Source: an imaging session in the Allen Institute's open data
# Seen, but answered too late: deep visual cortex in a mouse that brakes before it licks

By its score, this mouse barely did its task. It was meant to lick when a picture changed. It did so in time on 37% of changes, and it also licked on 25% of sham changes, when the picture stayed the same. Its legs showed that it saw much more. When a change caught it running, it braked 87% of the time, and the lick that followed often arrived just past the deadline.

This matters for reading the cortex. Excitatory neurons deep in primary visual cortex (V1) responded at least as strongly on most "misses" as on hits. Their extra response to a change shrank sharply on the few occasions when the mouse ran straight on. The same stop-and-go habit exposed a small set of neurons that fire as running resumes.

## The circuit and the experiment

V1 receives the retinal image through the thalamus, mainly in layer 4. Layer 5, just below, sends much of its output to other cortical areas and to subcortical centres that guide movement. The 206 excitatory neurons described here lay in one plane 375 µm deep, probably near the border of these layers. They carried the calcium indicator GCaMP6f, which brightens when a cell fires, and were imaged 31 times a second. Response sizes are percentage brightening after removal of the glow from surrounding fibres, the neuropil. "Inferred firing" means activity estimated from sharp rises in calcium; it stresses bursts and misses weak activity.

The mouse, a five-month-old male in the Allen Institute's Visual Behavior project, was head-fixed on a running disc. For an hour, one of eight natural pictures flashed for 0.25 s, with 0.5 s of grey between flashes. The picture repeated and then changed, and a lick within 0.75 s of the change earned water. Licking before the change postponed it. Occasionally a repeat was omitted. The mouse had trained on other pictures and had met these in three earlier sessions. Five minutes of grey screen came before and after the task, and ten showings of a 30-second film closed the session.

All measurements come from this one session. Other work is cited as such, and the mechanisms are interpretations.

## 1. Small sets of cells report each picture, and keep reporting it

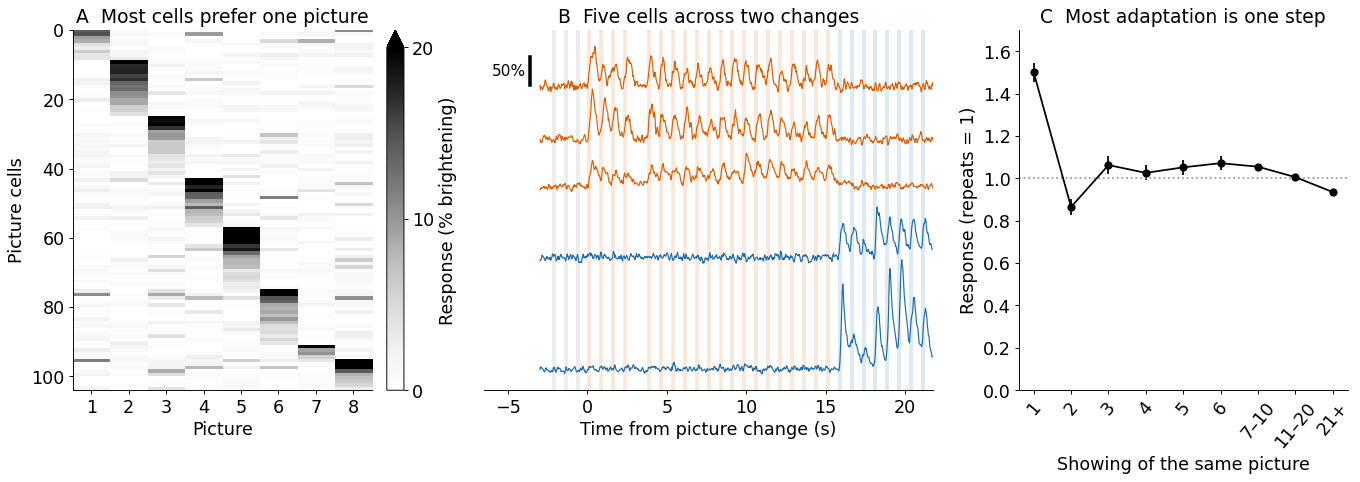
Half the neurons, 104 of 206, brightened consistently by at least 3% to one or more pictures (193 would pass if the neuropil's own response were largely left in). No cell did so when the flash times were scrambled. These "picture cells" were narrowly tuned: 69 answered just one picture, and the typical cell's second-best response was a quarter of its best (panel A). Each picture recruited 7 to 28 cells.

The typical response reached half its height 0.13 s after the picture appeared. The 20 strongest cells answered about 91% of the repeats of their picture (panel B shows five strong cells), against roughly half for the median picture cell. Together the neurons identified the picture on 98% of held-out flashes. After a change, they identified the new picture half the time at 0.08 s and 96% of the time at 0.15 s.

The first showing of a picture drew 1.5 times the response of later repeats, or 1.3 times after allowing for calcium left over from the previous flash. In inferred firing the ratio was about 3.4. This boost was significant in 39 cells, while four preferred repeats. Nearly all the adaptation came in one step (panel C). Responses stood at 1.06 on the third showing and still at 0.94 beyond the twentieth. The dip on the second showing mostly reflects calcium still fading from the large first response.

The cells therefore carry a durable report of what is on the screen, with a brief addition when it is new. A likely source of the addition is synaptic depression: inputs used by the last picture are weakened, while those used by the new one are fresh. A model with such synapses reproduces both neural adaptation and the errors of mice in this task (Hu et al., 2021, PMC8480767).

## 2. Most missed changes were noticed

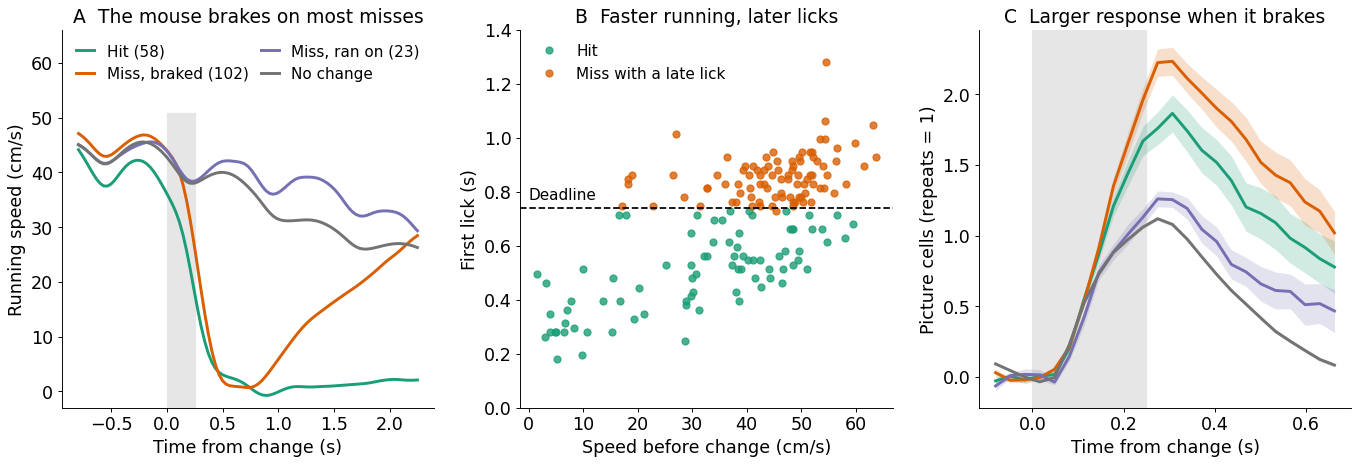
The mouse ran for 84% of the task, and its median speed was 33 cm/s. It nearly stopped in order to lick, which it did about every five seconds, often prematurely.

Of 219 scored changes, 183 came while it was running faster than 20 cm/s. On 160 of these it braked, meaning that it at least halved its speed within about 0.6 s. It did so after only 13% of comparable repeats. The braking trials included 102 of the 125 misses made while running (panel A). Speed had already fallen 5 cm/s below its usual course by 0.17 s after the change.

On 85 of all 138 misses, the mouse licked within one second. Counting those licks would lift its score from 37% to 76%, while licks to the 32 sham changes would rise only from 25% to 28%. The faster it had been running, the later it licked (rank correlation 0.61; panel B). It earned water on 64% of changes met at under 20 cm/s, but on 21% of those met at over 45 cm/s.

The simplest explanation is that stopping used up the time allowed. Anticipation may add to this, since a mouse already preparing to lick would be both slower on the disc and quicker to the spout. Speed was not the whole story: hits fell from 53% in the first 20 minutes to 29% in the last, although the mouse ran no faster. Still, hits and misses in this animal mostly separate timely reactions from late ones.

## 3. The boost for a new picture goes with the brake

Picture cells responded at 1.47 times their repeat level on running hits, and at 1.72 times on misses with braking. On the 23 changes that the mouse ran through, they responded at only 1.05 (panel C above, coloured as in A). Yet the population identified the new picture correctly on all 23.

Some change signal survived these failures. The cells' inferred firing was 1.6 times its repeat level, against 3.8 when the mouse braked. The neuropil, which pools many fibres, responded at 1.65 against 2.15. The cells had registered the picture, but marked it only weakly as new.

The 23 failures were unevenly spread. Thirteen were changes to one picture, number 4, and 18 fell in the last 20 minutes. But the difference in brightening held among changes to picture 4 alone, at 1.36 with braking against 1.02 without. Across all pictures it survived allowance for the old and new picture, elapsed time, speed, pupil size, gaze and brain movement (p = 0.002). Stopping did not itself enlarge responses: repeats followed by a spontaneous brake drew 0.95, and other repeats 0.98.

Whether these cells help to trigger the brake is unresolved. Their responses on braking and non-braking trials diverged at about 0.15 s, roughly when the legs began to slow. Calcium lags firing, so this timing cannot separate cause from consequence.

Omissions suggest that they are not the only trigger. When the same picture returned after a skipped flash, the running mouse braked on 57% of 54 occasions, 29 percentage points more than on matched repeats. Recovery from synaptic depression predicts such false alarms. However, these cells gave only about 1.2 times their usual response, and its size did not predict which returns drew a brake.

My guess is that the brake depends on a change signal pooled over much more of the visual system, and that these neurons carry one sample of it.

## 4. A busy minority fires after the picture ends

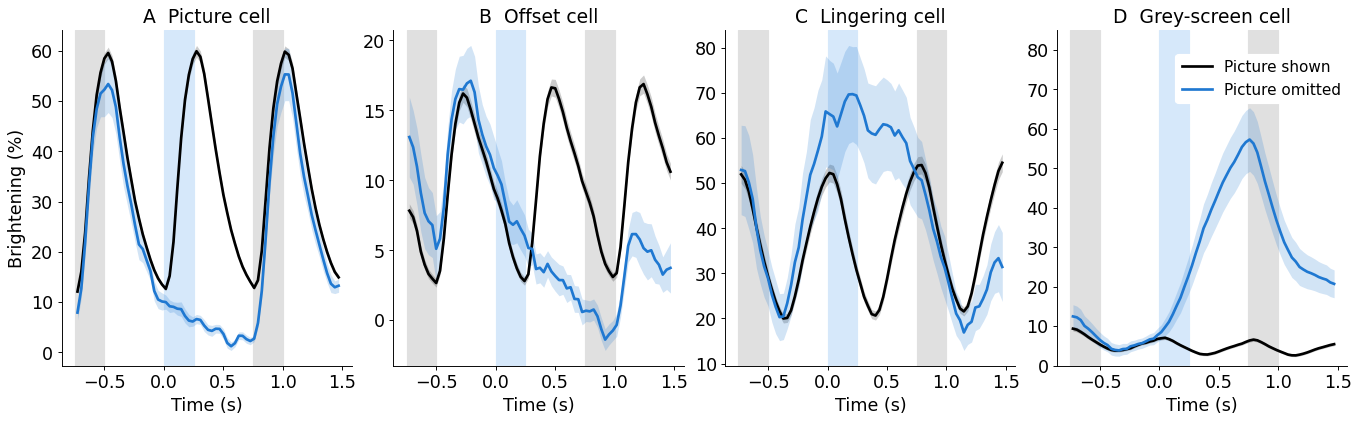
Picture cells fell quiet when their picture was omitted (panel A; the blue band marks the flash that was shown or skipped). They did not fill in the expected image.

Nineteen neurons, 9% of the total, fired in the grey gaps after particular pictures. Five were also picture cells. These "gap cells" produced 35% of all inferred firing during the task, about a third of that from a single cell. On the long grey screens, the median gap cell was about 40 times as active as the median picture cell, which was almost silent.

Most gap cells needed a picture to have just been shown. In 17 of the 19, the usual rise shrank by more than half when the flash was omitted (panel B), so they do not merely keep time with the rhythm. They probably respond to the picture's removal, although with flashes of fixed length a delayed response to its onset would look the same. Rebound from inhibition could drive them, as could tuning to the reversal of local contrast when a picture gives way to grey.

One cell held its activity much longer (panel C). Across 18 omissions of picture 4, it was still 57% above baseline more than a second after the picture had vanished, against 8% after other pictures. Such persistence was exceptional. During omissions, the population's inferred firing identified the preceding picture only 19% of the time, against 17% for always guessing the commonest. This plane shows little sign of remembering the picture through continued firing.

Five neurons increased their activity during omissions, and only one did so strongly, reaching 50% against 5% in ordinary gaps (panel D). That average came from bursts on about a third of omissions. It looks like a detector of surprise, but it was also the most active of all the cells on the plain grey screen, where no picture was due. Each flash may suppress it, and an omission release it. Omissions drove it to twice its grey-screen average of 23%, however, so a rebound or a true omission signal must add to that release. Electrical recordings in this task found that visual cortical firing ramps through omissions without a distinct response at the expected moment (Nitzan and Buzsáki, 2025, PMC12094227).

## 5. Picture responses weaken at a standstill, but ignore speed

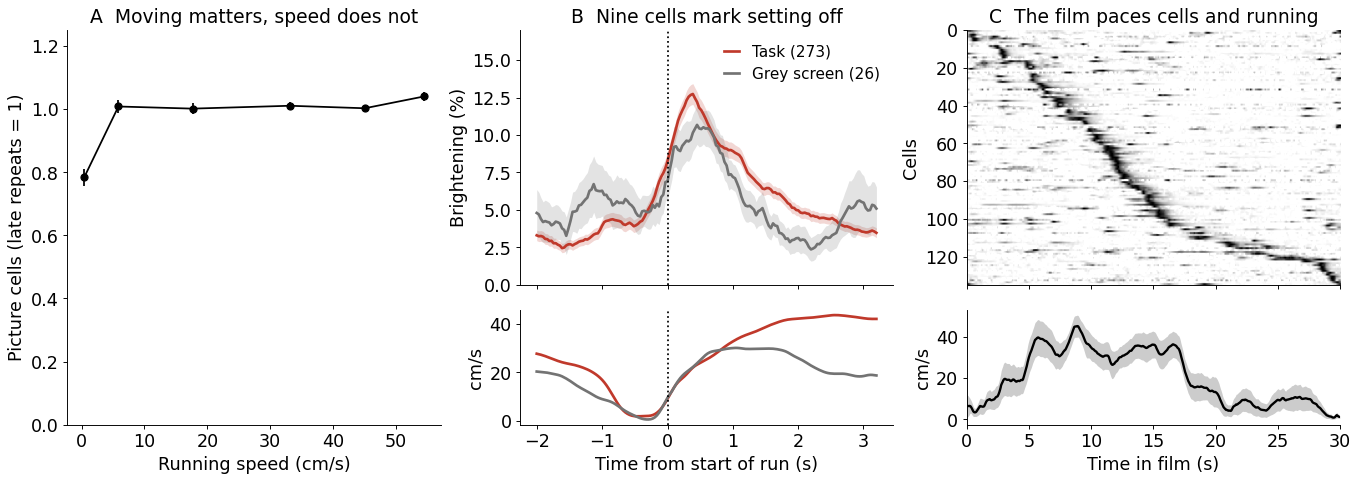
When the mouse stood still, picture cells gave 0.78 of their usual response. At about 6 cm/s they gave the full response, and a ninefold further increase in speed added almost nothing (panel A). Seventeen cells were significantly stronger during running, and none was significantly weaker. Among running flashes, six cells grew with speed and six declined.

The step survived allowance for gaze, pupil size and brain movement. Although 86% of the stationary flashes coincided with licking, licking while still moving left responses at full size. Most stops lasted under a second, and most slow flashes caught the mouse braking or setting off, so the curve describes brief pauses rather than rest or steady walking.

About eight minutes into the task, the pupil abruptly widened by 19% for nearly a minute, for no recorded reason, while the mouse slowed to 8 cm/s. Responses to the picture shown at the height of this episode rose to about 1.6, whereas those to the next picture were normal. A gradual 16% widening over the hour brought no increase: responses went from 1.05 to 0.99. Sudden arousal may raise responses further than running does, but the evidence is one episode and one picture.

Other work links running and sustained dilation to acetylcholine input to cortex, and rapid dilation to noradrenaline (Reimer et al., 2016, PMC5105162). A modulatory input that is engaged by any movement could explain the step. Neither transmitter was measured here.

## 6. A few neurons mark the moment of setting off

The mouse made 273 clear restarts during the task. About nine neurons fired a burst at these moments, beyond anything explained by the flashes (panel B above). No cell did so at shifted, arbitrary times. Their inferred firing, dominated by two cells, was three times that during the preceding stop and five times that during the fast running two seconds later. It peaked about 0.2 s after speed passed 10 cm/s, while the mouse was still accelerating. The remaining neurons rose about 1.6-fold. Four of the nine were also gap cells.

The burst followed rewarded stops, late licks and spontaneous stops alike, so it does not simply report the outcome. A weaker, less certain version appeared at 26 starts on the grey screen, carried by a few of the cells and missing from the strongest one. None appeared at 13 starts during the film. The brain shifted during braking, but eight of the nine cells kept their burst after allowance for that movement.

The eyes also moved at restarts. The burst was about twice as large with the biggest gaze shifts as with the smallest, but persisted when gaze barely moved. These neurons may receive a motor or arousal signal at the start of movement, with visual input from the moving eye added to it. During the task they report a transition, which a simple comparison of running with rest would blur.

## 7. Cells driven by the same picture fluctuate together, weakly

From one repeat to the next, two cells that preferred the picture on the screen varied together with a mean correlation of 0.051. Pairs in which only one cell was driven reached 0.009. Allowing for running, pupil, gaze, brain movement and time left 0.042 in the driven pairs. These values exclude what the cells share with the neuropil; with that largely left in, the two kinds of pair reached 0.10 and 0.08.

Being driven mattered more than sharing a favourite. Two cells that both answered the picture but had different favourites reached 0.04, and preference added nothing once response size was allowed for. Neighbours were more closely coupled: driven pairs within about 100 µm reached 0.09, against 0.04 for more distant pairs, although leftover local neuropil could contribute. Cells with the same preference were not significantly clustered.

On the grey screen, correlations were 0.01 to 0.02 whether or not cells shared a preference. The sets of picture cells thus showed no sign of reactivating as groups, although their near silence makes weak coupling hard to see. Similarly tuned neurons in upper layers of V1 are known to be preferentially connected (discussed in Muir et al., 2017, PMC5746254). Here, shared input that fluctuates from flash to flash, and shows up in whichever cells are firing, would be enough.

## 8. The film recruits cells that the pictures leave quiet

The film drove 135 neurons repeatably, including 52 of the 102 that were not picture cells. A typical cell was strongly active for about one second of the thirty (panel C above). Average responses exceeded 50% brightening in 56 cells, whereas picture changes achieved that in eight. Many apparently unresponsive neurons had probably just not been shown what they prefer.

Unexpectedly, the film also paced the mouse. With no reward on offer, it averaged 35 cm/s between seconds 5 and 17, and 7 cm/s during the last ten seconds. This pattern recurred across showings (p < 0.001). Three quarters of the film cells peaked in the first 17 seconds, so scene and running state are entangled in their apparent tuning.

At matched moments of the film, population activity was about 1.5 times as high during running as during rest. The same overall measure gave 1.45 in the task. Peak film responses changed more, by a median of 2.4-fold in 88 testable cells. Pupil size accounted for much of the population effect during the film, which points to arousal, although pupil and running were closely linked.

Finally, as recording began, the pupil constricted sharply, presumably because the screen had brightened. Fourteen neurons became strongly active for several seconds. Ten of them never matched that five-second level after the first minute, through the whole task and film, and only three were picture cells. After the film ended, the pupil dilated and five different neurons became active. Some cells may therefore respond to large changes in overall light, which the brightness-matched pictures do not provide. But these were single events, with neither lighting nor running recorded, and the first coincided with the start of laser scanning, which could itself have startled the mouse.

## What this adds up to

In this patch of deep V1, the identity of a picture is carried by small, reliable sets of neurons that keep responding through repetition, stopping and lapses of behaviour. What varies is the strength of their response: it rises with movement and with a new picture. A busier minority fires in the gaps between pictures and at the start of a run. A large boost for a new picture accompanied the mouse's first visible reaction, the brake. Whether that reaction earned water depended partly on how fast the mouse had been running.

